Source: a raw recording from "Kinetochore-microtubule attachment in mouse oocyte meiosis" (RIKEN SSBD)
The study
The authors examine how attachments between kinetochores and microtubules are regulated in space and time during meiosis I, and what Aurora B/C kinase activity does to them.

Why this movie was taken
The collection records kinetochores and chromosomes in live oocytes, with the Aurora B/C inhibitor AZD1152 stated to be added 3 h after nuclear envelope breakdown. The file name contains "AZD", but the frame of addition is not recorded and the set may include untreated controls, so treatment here is unsure. The stage at the first frame is also not recorded. Left: confocal fluorescence, maximum projection of 17 planes 1.5 µm apart; green is mEGFP-CENP-C (kinetochores), magenta is H2B-mCherry (chromosomes). Right: transmitted light, middle plane only. There are 43 frames, about 5.07 min apart, 0 to 212.7 min; 0.119 µm per pixel, 30 µm field. Depth is lost in the projection. Images are smoothed, gamma 0.8, with fixed contrast per channel; bleaching is uncorrected. Whole-field jumps are probably microscope re-centring. The recording was not selected for its content and may be uneventful.

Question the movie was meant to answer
How do the arrangement and movement of kinetochores and chromosomes in the oocyte change, if at all, over the recording?

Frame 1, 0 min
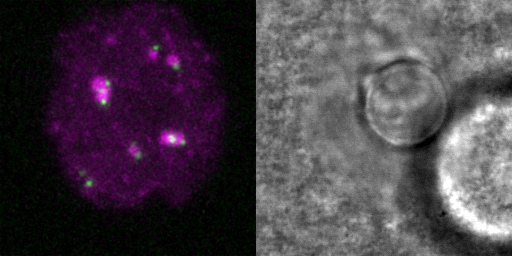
This is a mouse oocyte entering, or about to enter, meiosis I. Each of its 20 bivalents, a pair of homologous chromosomes held together by crossovers, carries two pairs of sister kinetochores. Normally, after nuclear envelope breakdown, microtubules assemble into a spindle without centrioles, and the sister kinetochores act together so that homologues are pulled to opposite poles. Early attachments are often wrong or unstable. Aurora B/C destabilises them, and the study asks when and where this matters by inhibiting the kinases with AZD1152.

At this moment the nucleus appears intact. H2B-mCherry marks mostly decondensed chromatin that fills a compartment about 22–25 µm across and stops at its edge. The smooth sphere of about 9–10 µm in transmitted light is probably the nucleolus; most compact chromatin masses lie at or just outside its rim in projection, but no continuous chromatin ring surrounds it, which resembles the non-surrounded-nucleolus type of prophase oocyte (PMC4016838). The larger granular body next to the nucleus is unidentified, perhaps an injected oil droplet.

CENP-C marks roughly a dozen foci, mostly on condensed chromatin. That is far fewer than 40 sister pairs, so centromeres are probably clustered, with some faint or overlapping in projection. No alignment is visible. If the drug came 3 h after breakdown, this frame precedes it.

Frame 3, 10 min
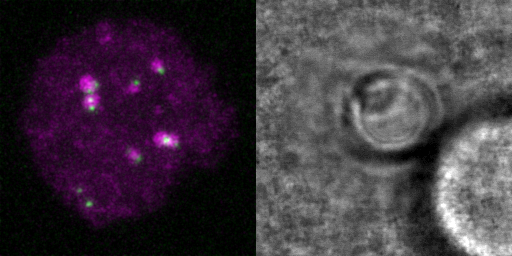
The oocyte is still holding its nucleus closed, so meiosis I chromosome movements have not begun. The nucleolus stays crisp and chromatin keeps a sharp boundary after 10 min, which favours an intact envelope. The envelope is probably pliable: the nucleus widens from about 22 to 26 µm in projection, and its outline becomes lobed, with an indentation facing the granular body. In other mouse oocytes, cytoskeletal activity jostles the nucleus in this way before breakdown; that is a plausible cause here, as is pressure from the neighbouring body.

Inside, chromatin masses keep their CENP-C foci but shift relative to one another. Two touching masses near the nucleolus, about 1.4 µm apart at first, spread to nearly 3 µm by 5 min and are about 2 µm apart by 10 min. Between 5 and 10 min one of the paired small masses moves a few micrometres inward relative to its neighbour. Part of this may be nuclear rotation seen in projection. With the envelope closed, cytoplasmic microtubules cannot reach kinetochores, so these shifts are probably not spindle-driven.

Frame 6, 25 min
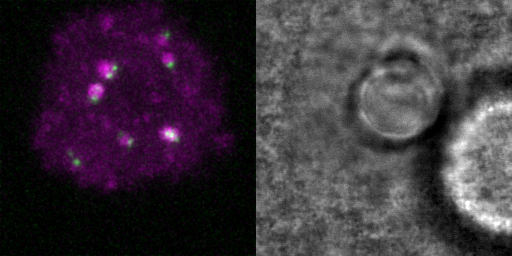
The oocyte is still before nuclear envelope breakdown at 25 min: the nucleolus is intact and chromatin stays within a bounded nucleus. The nuclear outline remains pliable, nearly round at 20 min and angular, with small outward bulges, at 25 min. Such reversible changes fit fluctuating cytoskeletal forces better than steady collapse, though the forces themselves are not labelled.

The earlier suggestion of nuclear rotation gains support. Widely spaced chromatin masses and CENP-C foci turn together, mostly by about 5–25° clockwise in projection. Rotation in one plane is not the whole story: the small mass that had moved inward swings past its neighbour to the nuclear periphery, and the pair beside the nucleolus spreads from about 2 to 3 µm. Local chromatin movement or tilt in depth could explain these differences. A dark curved feature overlying the nucleolus also shifts, but it could be a separate small body at another depth, so it says little about nucleolar turning. CENP-C foci travel with their chromatin, and no spindle-like alignment appears.

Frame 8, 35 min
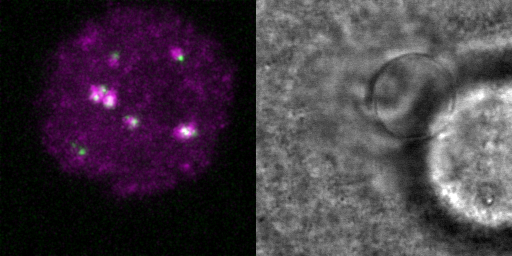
The oocyte is still prophase-arrested or just short of envelope breakdown: chromatin stays inside a sharp boundary around an intact nucleolus, and the nucleus returns from an angular to a nearly round outline by 35 min. That recovery again fits an intact, pliable envelope.

The contents rearrange faster than before. One small CENP-C-bearing mass separates from its neighbour, from about 2.4 to more than 7 µm in 10 min, while the pair beside the nucleolus overlaps at 30 min and resolves again about 1.8 µm apart. Opposed shifts like these suggest the nucleus is rolling in depth, so the in-plane clockwise turn does not simply continue. Some independent chromatin movement remains possible; nothing indicates spindle pulling. A ring-like feature about 4–5 µm across appears within the nucleolar outline and changes place; it may be a small body above or below the nucleolus rather than part of it.

The granular body now overlaps the nucleus and nucleolus in projection, so it probably lies partly above or below the nucleus.

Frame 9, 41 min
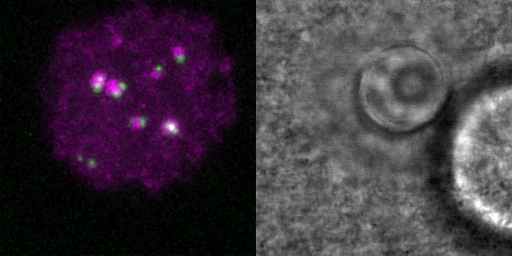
The oocyte still keeps its nucleus closed at 41 min. Chromatin ends at a sharp edge and the probable nucleolus is still a crisp sphere about 10 µm across; in other mouse oocytes, the nucleolus disappears around envelope breakdown (PMC4016838). The nuclear outline has become scalloped at almost unchanged width, so the envelope is probably being deformed locally again, perhaps by cytoskeletal forces.

The contents keep reorganising. Two well-separated chromatin masses approach each other, from more than 6 to 4 µm apart, while the pair near the nucleolus spreads from roughly 1.8 to 2.3 µm. A small mass also appears to move about 5 µm, if it is the same one. CENP-C foci stay with their chromatin. These opposing shifts still fit rolling in depth plus some independent movement, not spindle pulling. The ring-like feature seen through the nucleolus moves across it as well, which adds motion but not proof that the nucleolus turns.

The granular body moves about 3 µm away and no longer overlaps the nucleolus. The nucleus does not follow, so the two are not rigidly attached.

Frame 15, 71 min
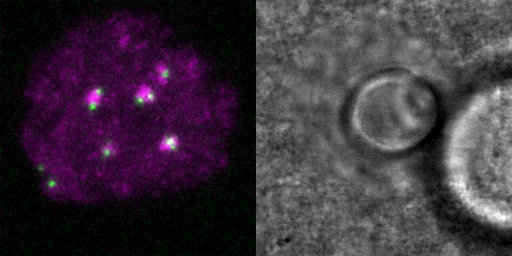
The oocyte still shows no envelope breakdown at 71 min: chromatin remains confined and the probable nucleolus stays a crisp sphere about 10 µm across. This favours a sustained prophase arrest or a slow resumption over imminent breakdown. The nuclear outline still deforms reversibly, notched at 66 min and then flattened along one side as the nucleus widens from about 23 µm at 61 min to 26 µm.

Chromatin movement is uneven. The pair near the nucleolus stays 2–3 µm apart until 56 min, then spreads to about 6 µm, far more than nuclear widening could explain. A smaller mass swings within about 3 µm of one member at 66 min and is 6 µm away by 71 min. CENP-C foci follow their chromatin throughout.

The overall constellation nevertheless remains recognisable, so the nucleus probably rocks back and forth with tilt in depth, rather than rolling steadily, while some chromatin shifts independently. No spindle-like alignment appears, and a drug addition 3 h after this oocyte's own breakdown cannot have occurred yet.

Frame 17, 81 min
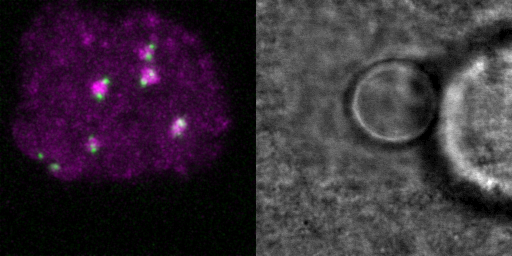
The oocyte is still before envelope breakdown at 81 min. Chromatin remains confined, and the probable nucleolus is a crisp sphere about 10 µm across. The nucleus keeps yielding locally: its outline indents into two lobes at 76 min and stays notched at 81 min, probably under cytoskeletal force.

Chromatin movement again has two components. The pair near the nucleolus closes from 6.0 to 4.9 µm, then returns to 6 µm, which fits rocking in depth. However, one small mass swings about 45° counterclockwise around its neighbour while another turns clockwise relative to the chromatin nearby. A single in-plane rotation cannot do both, leaving tilt or independent movement. The ring-like feature seen through the nucleolus shifts to its edge by 76 min and fades by 81 min while the nucleolar outline stays fixed and round, as expected of a separate body sliding past it.

CENP-C foci stay on their chromatin. Two small masses now each show two foci about 1.3 µm apart, probably revealed by reorientation or overlap rather than by kinetochores being pulled apart.

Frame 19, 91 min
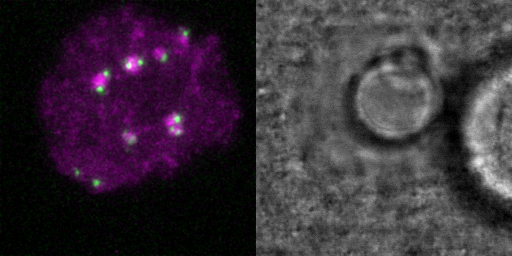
The oocyte is still holding its nucleus closed at 91 min: the nucleolus persists and chromatin stays confined, so microtubules probably still cannot reach it. The nucleus keeps deforming, becoming more angular and scalloped by 91 min with a ridge of H2B signal along one side, perhaps a fold.

Chromatin rearranges quickly. One mass moves toward another from about 10 to 8 to 5 µm, while an upper pair closes from 5.9 to about 4 µm by 86 min and then stays near there. By 91 min several masses ring the probable nucleolus in projection. In other mouse oocytes, pericentromeric chromatin often associates with the nucleolus, but rolling in depth could also produce this pattern.

A mass carrying two CENP-C foci at 81 min appears to become two masses about 3.5 µm apart, each with its own focus. If I have matched them correctly, overlap explains that earlier doublet. A small, unidentified rounded body now emerges from behind the nucleolar edge, on the side to which the ring-like feature had moved; that feature was therefore probably this separate body, not nucleolar structure. The nearby row of masses is probably not spindle alignment.

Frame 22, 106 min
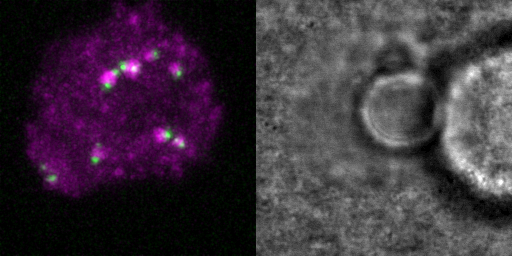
The oocyte still holds its nucleus closed at 106 min. Chromatin remains confined at about 24 µm width while the outline bulges and flattens, and the probable nucleolus stays crisp and round. Nothing here points toward breakdown.

The contents again move unevenly. The nucleolus goes from central to about 2 µm off-centre, toward the granular body, as the gap between them closes from 4 to under 1 µm, mostly by 96 min. The nucleolus stays round, so there is no sign that it is being squeezed.

Several chromatin masses keep near the nucleolar rim despite its shift, which modestly favours a real association. One other mass moves outward from about 4.5 to 7.6 µm from the nucleolar centre, perhaps through tilt or independent movement.

The upper pair spreads to nearly 6 µm, then closes abruptly to 3 µm after 101 min, bringing their CENP-C foci into a near-continuous row. A spindle is not needed to explain this: neighbouring masses have simply converged in projection.

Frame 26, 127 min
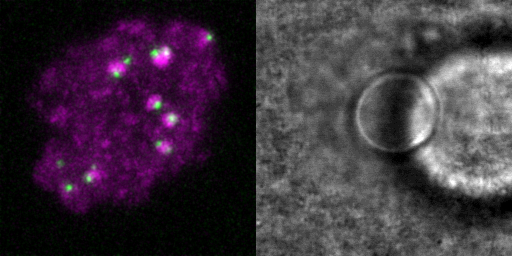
The oocyte still holds its nucleus closed at 127 min: chromatin remains confined and the probable nucleolus is crisp and round. The nucleus now bulges into a lobe at one end, bounded by a notch that has persisted since about 116 min, so this deformation is longer-lived than earlier ones, though probably still cytoskeletal.

The kinetochore row dissolves within 5 min, supporting chance convergence. After 122 min, one CENP-C-bearing mass leaves its neighbour, from about 2.5 to more than 5 µm apart, and approaches the lower pair over the nucleolus. Another moves into the lobe. A peripheral mass meanwhile travels clockwise, so uniform in-plane rotation cannot explain everything. One mass's two CENP-C foci spread gradually from about 1.1 to 2 µm, probably through reorientation or separation of clustered centromeres, not spindle pulling.

The granular body abruptly overlaps the nucleolus, and a bright crescent appears just where they overlap. Optical overlap at different depths explains it better than a change within the nucleolus.

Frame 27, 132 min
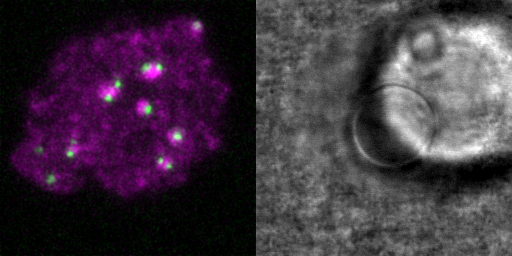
The oocyte still holds its nucleus closed at 132 min: chromatin remains confined and the probable nucleolus is still a smooth sphere. The nucleus stays elongated, about 28 µm along its lobed axis and 21 µm across it, while the lobe and its notch persist and swing clockwise. The three CENP-C-bearing masses there move together in roughly that direction, so the lobe is probably a local bulge carrying its contents.

Part of the last rearrangement reverses. The mass that had approached the lower pair separates from it, from about 3 to 5 µm, and returns toward its former neighbour, from more than 5 to about 4.3 µm. The peripheral mass now goes counterclockwise. This favours to-and-fro motion or tilt over directed pulling. The widest CENP-C doublet holds near 2 µm, so it is not steadily separating.

The granular body's edge now continues as a band across the undistorted nucleolus. This strengthens the view that the bright crescent comes from overlap at different depths, with no sign of squeezing.

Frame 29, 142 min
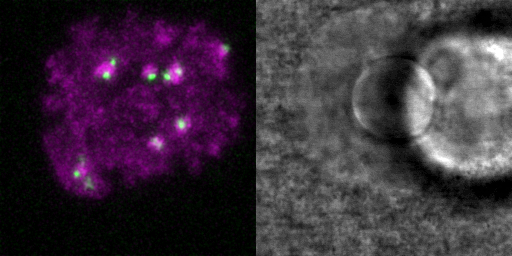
The oocyte still holds its nucleus closed at 142 min: chromatin remains confined and the probable nucleolus is a crisp sphere about 10 µm across. The nuclear outline stays pliable, bulging at 137 min near the peripheral mass and losing that bulge by 142 min, while the older lobe narrows and its three CENP-C-bearing masses crowd together.

Chromatin partly turns around the nucleolus, but not as one body. One outer mass of the upper row swings clockwise by about 40° and the lower pair by roughly 10–15°, whereas the other outer mass hardly turns. All four stay near the rim as the nucleolus shifts about 3 µm, and the mass overlying the nucleolus slides outward from about 2 to 3 µm from its centre. This strengthens the case for nucleolar association, with chromatin sliding or tilting around the surface. The lobe swings the opposite way, so it probably deforms independently.

The lower mass's CENP-C doublet merges while the widest doublet stays just under 2 µm. Reorientation explains this better than kinetochore pulling; the new upper row is probably chance alignment, not a spindle.

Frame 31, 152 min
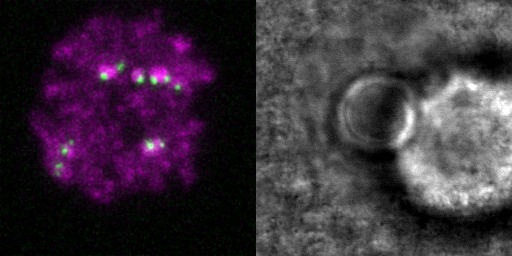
The oocyte still holds its nucleus closed at 152 min: chromatin stays confined and the probable nucleolus remains round. The nucleus recoils from its longest stretch so far. It extends to about 29 µm along its lobed diagonal at 147 min, then rounds to about 24 µm by 152 min as the lobe is drawn in, leaving its CENP-C-bearing masses along the periphery. This reversal fits fluctuating cytoskeletal force on a pliable, closed envelope.

Chromatin stays near the nucleolar rim as the nucleolus shifts about 3 µm, further supporting association. The lower pair converges from 3.5 to about 2.3 µm, then overlaps, while two upper masses merge at 147 min and appear separate again by 152 min. The peripheral mass probably joined the upper row, whose alignment still needs no spindle.

A bright crescent on the nucleolus persists after the granular body clears it, so refraction or focus contributes as well as overlap.

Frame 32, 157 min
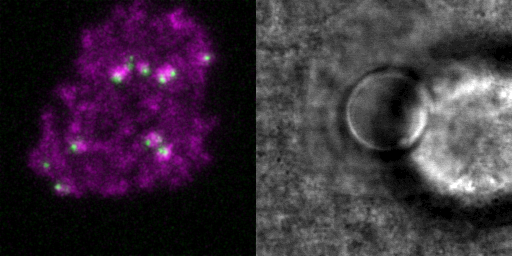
The oocyte still holds its nucleus closed at 157 min: chromatin remains confined and the probable nucleolus is round. The nucleus springs back from its brief rounding, stretching from about 24 to 27 µm as a lobe reappears below a notch at the end drawn in at 152 min. This site thus deforms repeatedly, perhaps because cytoskeletal pushing recurs there or the envelope is locally slack.

The crowded group in that lobe spreads with it: its outer CENP-C-bearing masses go from roughly 2 to 5 µm apart, a third focus between them. Across the nucleus, a focus leaves the upper row, if matched correctly, and reaches the periphery about 5 µm away. That supports the view that the row was a temporary alignment. The remaining upper masses shift about 1 µm in the same direction as the nucleolus, again favouring association with its rim.

The lower overlapping pair resolves to about 2.5 µm apart, so that merger was only projected overlap or a brief approach.

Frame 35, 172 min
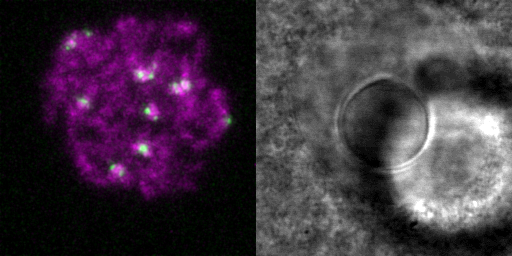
The oocyte still holds its nucleus closed at 172 min, but its contents make their largest coordinated turn so far. CENP-C-bearing masses at the lobed end travel clockwise along the periphery by roughly 90° over 15 min, in steps that all go the same way. The mass inward of them, the lower pair and the opposite peripheral mass also end up clockwise, by about 40–45°. This shared direction favours turning of the whole nucleus, with the unequal angles left to tilt in depth or local chromatin movement.

The outline deforms meanwhile: notches nearly pinch off a lobe without CENP-C foci at 167 min, then the nucleus rounds to about 22–24 µm. Deformation here weakens the idea of one recurrently slack site. Cytoskeletal forces outside the nucleus could drive both turning and bending.

Chromatin itself is beginning to change. H2B signal brightens and coarsens, with darker gaps opening in it, and resolvable CENP-C foci rise from about 14 to 18 as some clusters loosen. Early condensation is the likeliest reading, although reorientation could reveal extra foci. The lower pair overlaps at 167 min, then probably separates to about 4 µm. The nucleolus stays round, so spindle pulling remains unlikely.

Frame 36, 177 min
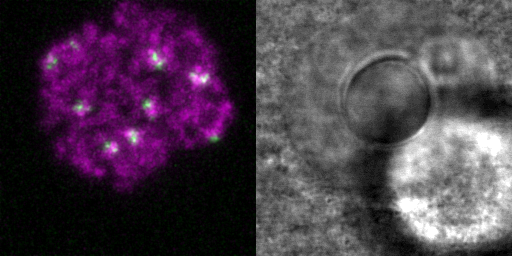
The oocyte still holds its nucleus closed at 177 min, with its nucleolus intact and chromatin confined, and the coordinated clockwise turn breaks up. The two CENP-C-bearing masses that led it reverse about 15–20° counterclockwise along the periphery, roughly 3 µm, staying about 3 µm apart. The opposite peripheral mass continues clockwise by a similar angle. The turn was therefore an episode, and these opposing shifts fit tilt or independent movement better than steady rotation.

The round nucleolus moves nearly 3 µm away from the granular body, whereas the nucleus as a whole moves only about 1 µm. Several masses follow it, while two barely move; most stay at a similar distance from its centre. Chromatin may thus slide around the rim rather than be rigidly fixed to it.

The bright crescent disappears as the granular body clears the nucleolus, again favouring optical overlap as its main source here. The nuclear outline is now concave facing that body, through either contact or cytoskeletal force. Nothing suggests spindle pulling.

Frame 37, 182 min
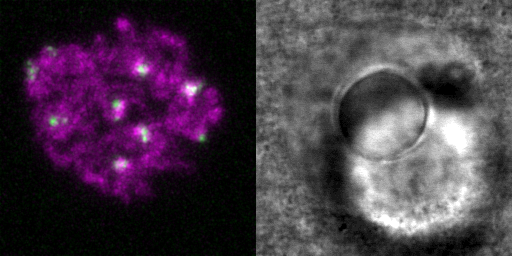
The oocyte still holds its nucleus closed at 182 min, and its contents now swing partly back from the earlier clockwise turn. Relative to the nucleolus, both lower CENP-C-bearing masses and several peripheral ones turn counterclockwise, if matched correctly, by amounts ranging from a few degrees to more than 30°. This reversal supports to-and-fro rocking rather than sustained rotation.

Uniform turning cannot explain everything. The mass overlying the nucleolus crosses its centre by about 3 µm, opposite to the nearer lower mass, while the lower pair spreads from about 3 to 4.4 µm. Rolling in depth would produce such opposite motion if those masses lie on different faces of the nucleolus; independent sliding is also possible.

The granular body moves nearly 4 µm relative to the nucleus and again overlaps the nucleolus. The bright region returns while the nucleolus stays round, further supporting optical overlap rather than internal change. Chromatin continues to coarsen, with darker gaps between brighter strands, but the nucleolus persists, so spindle pulling is still unlikely.

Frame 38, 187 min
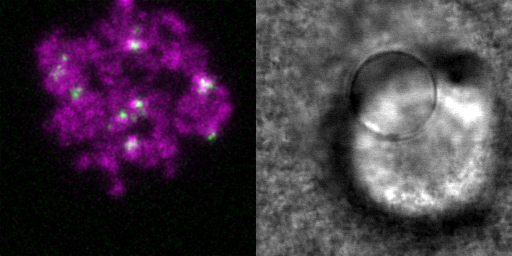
The oocyte's chromatin is condensing into a coarser network by 187 min. Dark gaps open within the H2B-mCherry signal and its lower margin breaks into narrow projections separated by notches, while overall width stays near 24 µm. The projections may be chromatin strands drawing together, an infolding envelope, or both; H2B alone cannot separate these. The nucleolus stays a crisp sphere, so this need not mean that breakdown has begun.

The nucleus, nucleolus and granular body shift together by roughly 2.4 µm, probably through re-centring or whole-cell drift. Relative to the nucleolus, the upper CENP-C-bearing mass turns counterclockwise by about 20° while two right-hand peripheral masses turn clockwise by 10–12°, so the last counterclockwise swing does not continue as a whole. The upper mass and nearest right-hand mass spread from about 6.3 to 9.7 µm, while the two foci over the nucleolus close from more than 4 to 2.2 µm, if matched correctly. These opposing shifts fit tilt, or deformation carrying nearby chromatin, rather than spindle pulling.

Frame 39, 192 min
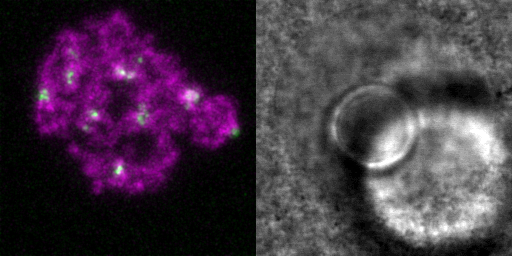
The oocyte's chromatin is resolving into strands and loops at 192 min, around a nucleolus that is still intact. Dark spaces separate bright H2B-mCherry strands across the nucleus; this fits chromatin condensation before breakdown. The narrow lower projections are replaced by a rounded, loop-like bulge, so that local shape change was reversible. On the opposite flank, a lobe about 5 µm across is nearly pinched off, joined by a narrow neck, with a CENP-C focus at its outer tip. Cytoskeletal force on a slack envelope could produce it, as could condensing chromatin pulling away from its neighbours.

The nucleolus moves about 4 µm, more than the nuclear outline does, and the uppermost and lowest CENP-C-bearing masses move with it by roughly 3.5 µm. They stay near its rim, strengthening the case for association. The two foci over it probably spread from about 2 to more than 5 µm, if matched correctly. The nucleolar rim switches from dark to bright, indicating changed focus, so movement in depth probably contributes. Spindle pulling remains unlikely.

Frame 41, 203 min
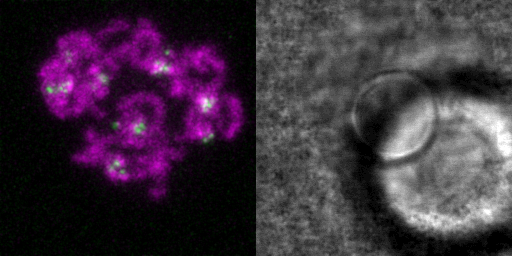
The oocyte's chromatin separates into distinct rounded domains by 203 min, many carrying a CENP-C cluster, most sharply in the last 5 min. H2B-mCherry is brighter in these domains and their loop-like edges and much weaker between them, at an almost unchanged overall width. This carries further the coarsening that was already under way, so condensation is the better explanation than a nucleus folded until it looks segmented. In another oocyte from this session, similar domains form while the nucleolus is intact, about 10 min before it vanishes.

The crisp 10 µm nucleolus still argues against completed breakdown here. Now that chromatin no longer fills the nucleus, its edge cannot show whether the envelope is closed, and the beginning of breakdown cannot be excluded.

A chromatin loop overlies the nucleolus, leaving a dark arc where the nucleolus probably excludes chromatin. The necked lobe retracts, bringing its tip CENP-C focus from nearly 7 to 3.9 µm from its neighbour, while the lowest cluster opens into several foci and the visible total passes 20. No bipolar alignment appears.

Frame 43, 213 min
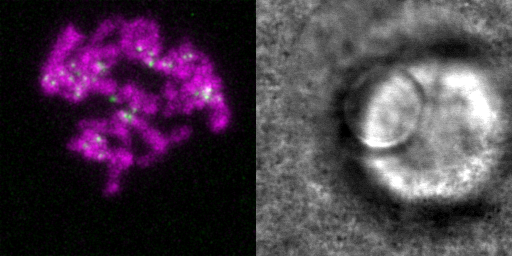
The oocyte is probably condensing its chromatin into separate bivalents and releasing its clustered centromeres, as it would on resuming meiosis I. The rounded, loop-edged domains tighten into dense, irregular strands, with arm-like projections and dark gaps, as the projected chromatin area shrinks by about a tenth in 10 min. CENP-C resolves from compact clusters into roughly 25–35 smaller foci, most clearly by 213 min, when one group spreads over several micrometres. Because this happens in several regions together, tilt alone is a poor explanation, and it supports the early suggestion that clustering kept the visible count well below 40.

The probable nucleolus remains round, at about 9–10 µm, so breakdown may be near or beginning but is not shown. In another oocyte from this session, chromatin of similar appearance is followed within about 10 min by shrinkage and loss of the nucleolus, and elsewhere the nucleolus also disappears at breakdown (PMC4016838), so this oocyte probably stands just before that step. Chromatin no longer outlines the nucleus, so H2B cannot report the envelope. No spindle-like alignment or homologue separation appears by the end, so the recording does not reach 3 h after breakdown, the stated time of AZD1152 addition.

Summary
This mouse oocyte spends the movie in meiotic prophase, before its kinetochores meet a spindle. From 0 to about 150 min, largely decondensed chromatin fills a nucleus about 22–28 µm across around a round, 10 µm nucleolus. CENP-C marks 11–14 clusters on compact, probably pericentromeric, chromatin, several near the nucleolar rim. These clusters shift to and fro, with a clockwise turn at 157–172 min and partial reversal at 177–182 min. The nuclear outline repeatedly bulges and recovers, probably under cytoskeletal force.

From about 155 min the chromatin changes gradually. Gaps open in it, clearly by 187 min, and visible CENP-C foci rise from about 14 at 157 min to 18 at 172–192 min. By 203 min chromatin forms separate domains, and by 213 min dense, irregular strands with roughly 25–35 foci; the projected chromatin area has fallen by about a fifth since the start. Shrinkage of the nucleus also precedes breakdown in some other mouse oocytes (PMC4016838). The oocyte is therefore probably resuming meiosis I, with bivalents individualising before attachment. The nucleolus remains round at 213 min, so breakdown is probably close but not shown.

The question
The movie answers it partly. Kinetochore and chromosome arrangement does change: CENP-C clusters move irregularly without lasting order (0, 71, 132 and 177 min), then disperse as chromatin condenses (slowly from about 157 min, quickly at 203–213 min). Some apparent movement is tilt or re-centring, because depth is lost in projection.

The movie does not address kinetochore–microtubule attachment or Aurora B/C. Microtubules are unlabelled, and no spindle-like alignment, oscillation or homologue separation appears. Breakdown is not demonstrated, so addition 3 h after it should fall beyond this recording. These movements are best read as pre-treatment behaviour; whether the oocyte was later treated is unknown.

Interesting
1. CENP-C clusters disperse as chromatin condenses (from about 157 min, mostly 203–213 min). Condensation may pull apart shared pericentromeric domains and free kinetochores for attachment. Another oocyte of the session disperses its foci in the same order, and its nucleolus vanishes as it does so. I am fairly confident of dispersal, less of cause. Track foci in 3D with a major-satellite label and a lamin marker, while blocking CDK1 or depleting condensin.

2. The nucleus deforms reversibly and its contents rock (most clearly 132–182 min). Cytoplasmic actin or microtubules may agitate it, perhaps mobilising chromatin; in other prophase oocytes, actin-positive vesicles move both nuclei and injected oil droplets (PMC7054987). Movement is clear; its driver and the envelope's exact shape are not. Label the envelope, image faster in 3D, and disrupt each cytoskeleton separately.

3. H2B-mCherry brightens throughout, despite uncorrected bleaching: summed projected signal rises about 1.7-fold from 0 to 213 min, beginning before overt condensation. Compaction alone should concentrate signal rather than add so much, so new reporter is probably still being translated and entering chromatin. Another oocyte of the session keeps brightening after its nucleolus is lost. Projection limits the measurement. Measure summed 3D nuclear intensity, block translation, and compare oocytes held in prophase.

